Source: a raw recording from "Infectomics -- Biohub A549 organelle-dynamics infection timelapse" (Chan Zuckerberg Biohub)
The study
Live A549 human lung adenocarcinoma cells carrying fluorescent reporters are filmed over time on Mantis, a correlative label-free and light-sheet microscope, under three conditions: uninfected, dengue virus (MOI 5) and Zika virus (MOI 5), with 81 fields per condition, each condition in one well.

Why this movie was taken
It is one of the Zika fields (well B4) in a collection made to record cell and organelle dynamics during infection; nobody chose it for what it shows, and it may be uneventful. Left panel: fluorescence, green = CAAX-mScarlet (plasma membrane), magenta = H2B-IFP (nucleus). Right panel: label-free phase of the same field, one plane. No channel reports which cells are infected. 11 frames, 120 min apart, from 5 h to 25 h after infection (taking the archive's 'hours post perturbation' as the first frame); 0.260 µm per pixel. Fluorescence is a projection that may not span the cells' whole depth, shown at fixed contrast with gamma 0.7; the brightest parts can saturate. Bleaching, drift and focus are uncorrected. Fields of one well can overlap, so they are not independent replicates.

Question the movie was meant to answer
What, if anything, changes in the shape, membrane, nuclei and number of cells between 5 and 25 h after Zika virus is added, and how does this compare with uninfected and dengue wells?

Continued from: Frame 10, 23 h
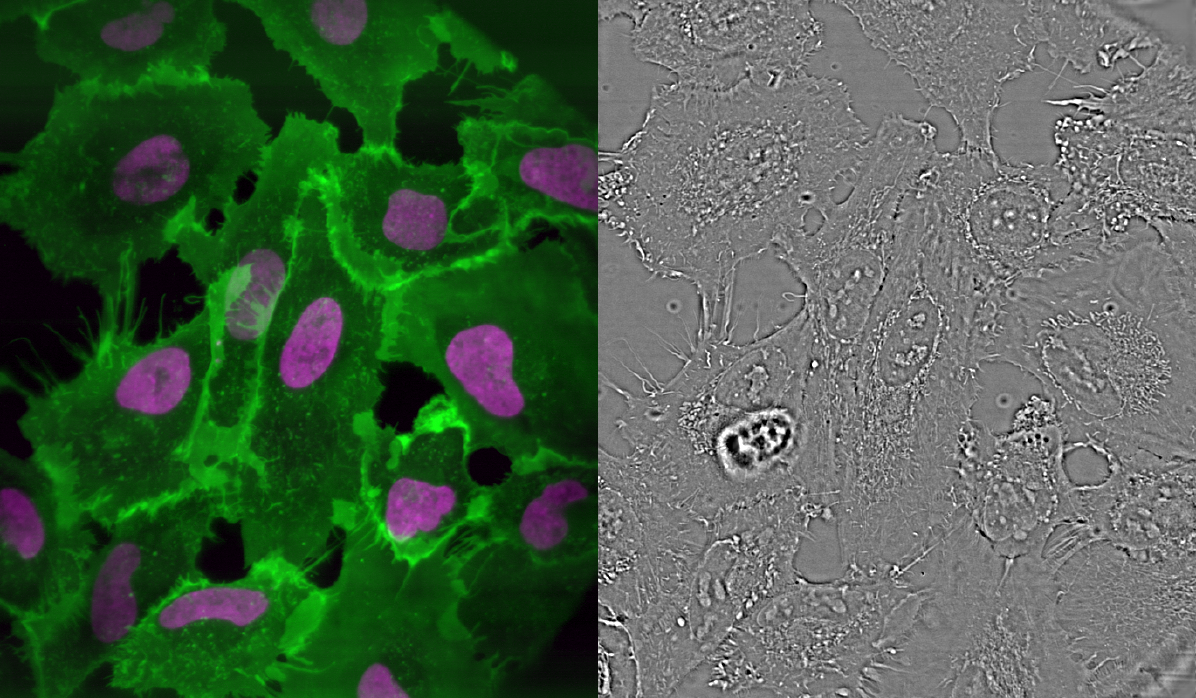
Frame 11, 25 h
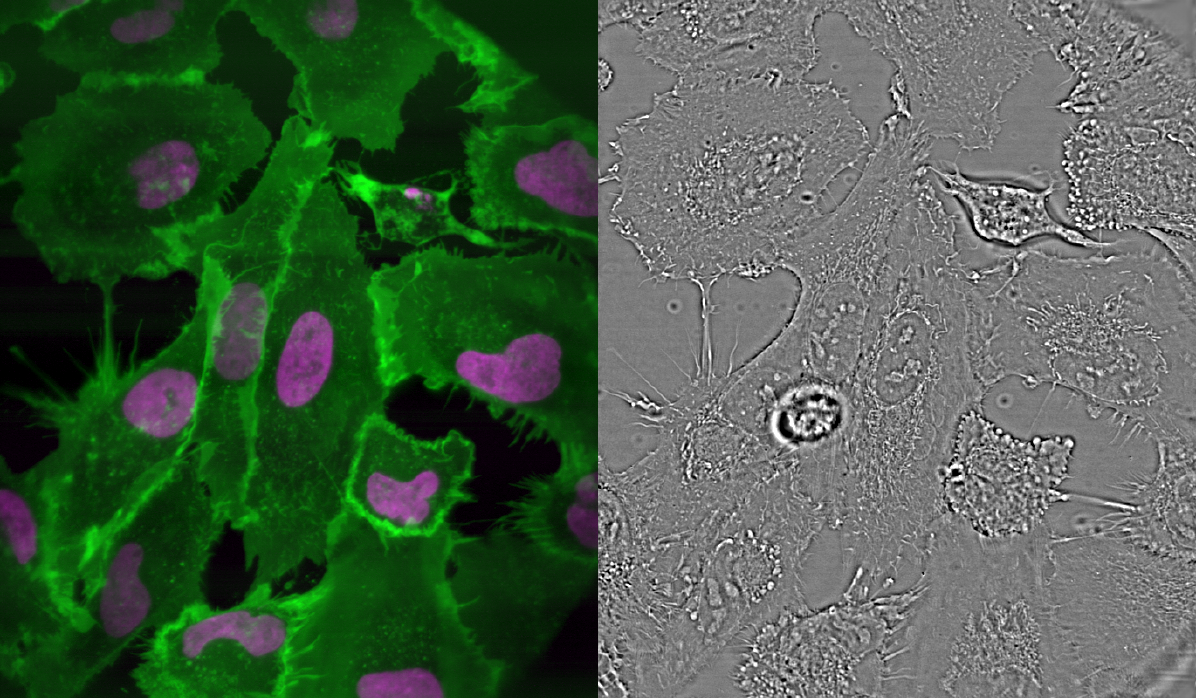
A second cell is probably dying. The small cell above and right of the central cell was spread, with a full interphase nucleus, at 23 h. In its place is a shrunken, refractile body held by taut CAAX-rich tethers, with only a small, bright H2B remnant. Chromatin collapse with lost spreading fits apoptosis better than mitosis, although its identity across two hours is inferred.

The contracted daughter I suspected of early death has lost its blebbed mass but stays attached, with a CAAX-rich rim and dense phase granules, and has pulled away from the neighbour on its right. Its nucleus is now deeply indented, and its sister's nucleus at the bottom is bent. The nuclei to the right are also indented, but they were already bent hours earlier, so only part of this is new. Zika factories might indent nuclei, but so could contractility.

The earlier corpse has become rounder and now straddles the border between the crawling cell and the wedged cell beside it. That border runs on beneath it, and the nucleus it partly covers keeps a smooth oval outline, so the remains probably lie on top of the sheet rather than inside a cell.

Two probable deaths, both late, suggest a shift from growth toward loss, but two events in one field cannot show that Zika causes it.

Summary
A549 cells form a loose sheet in which adhesion, actomyosin-driven crawling, division and death together set cell shape and cover. From 5 to 13 h spreading and division dominated. Two compact cells had probably respread as daughters by 7 h, and a pair with condensed chromatin at 9 h had re-expanded its nuclei by 11 h. Lamellae overlapped neighbours, and bare substrate fell from about 20% of the field to 9% by 13 h. The central nucleus then narrowed, from about 250 µm² at 11 h to 145 µm² with a chromatin tail at 17 h, and recovered to 235 µm² by 21 h while its cell stayed spread; a neighbour's nucleus crumpled at 15 h. From 15 h contacts were repeatedly lost and bare substrate returned to about 20%, although crawling still closed some gaps. One cell probably died by apoptosis by 21 h, and a neighbour covered the site by 23 h. A second probably died by 25 h, when one daughter of the 9 h division had contracted. Identities across two-hour gaps are inferred, and no marker shows which cells were infected.

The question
This field changed from a closing, proliferating sheet to a gappier one with a contracted cell, two probable deaths and no clear net gain in cells: nuclei in view went from 13 to a peak of 16 and then 14. A second Zika field rose from 18 to 24 nuclei at 21–23 h, then fell to 19, with a probable death at 25 h. Three uninfected fields kept gaining nuclei (12 to 24, about 21 to 33, 14 to 20), stayed as covered or became more so, and showed no equally clear late death. One sparse dengue field went from 8 to 11 and back to 9, reopened gaps and had a blebbed, detached cell at 25 h. Late loss therefore looks commoner with virus, but crawling across frame edges, different starting densities and one well per condition prevent attribution to Zika. In other work at a lower dose, Zika titre in A549 cells rose sharply from 16 h and most death came at 48–72 h (PMC8265652), so an early effect would be only the beginning.

Irregular nuclei were somewhat commoner at 25 h in the two Zika fields (10 of 23 whole nuclei) than in the uninfected ones (12 of 55), but touching nuclei inflate both counts, and uninfected cells also carry dumbbell and C-shaped nuclei. CAAX-rich bands rearranged with contacts; bleaching and saturation prevent reading intensity as membrane amount.

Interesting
1. Both daughters of the 9 h division have bent or indented nuclei at 25 h, one beside dense granules in a contracted cell, while other indented nuclei were bent hours earlier. In A549 cells Zika replication vesicles cluster on one side of the nucleus in about 80% of infected cells by 24 h (PMC13288479), so perinuclear factories might do this, as might contractile strain. I am confident of the shapes, not the cause. Viral NS3 or dsRNA and vimentin staining of the same cells would test this, as would myosin inhibition and blind scoring across all three wells.

2. The first corpse was probably not engulfed whole. It became one compact body over the neighbour by 23 h, but at 25 h it straddled two cells whose border ran undisturbed beneath it, so it more likely lies on top. Small H2B specks near the border at 23 h could still be ingested fragments. Confidence is moderate, since phase is one plane. Faster three-dimensional imaging with a pH-sensitive corpse label and a lysosome marker would decide.

3. The cell that probably died by 21 h had a crumpled nucleus and coarse perinuclear granules at 15 h, but the central cell's nucleus deformed and recovered. Crumpling with granules might precede death; one case makes this weak. Tracking many cells with caspase and infection reporters at shorter intervals would test it.

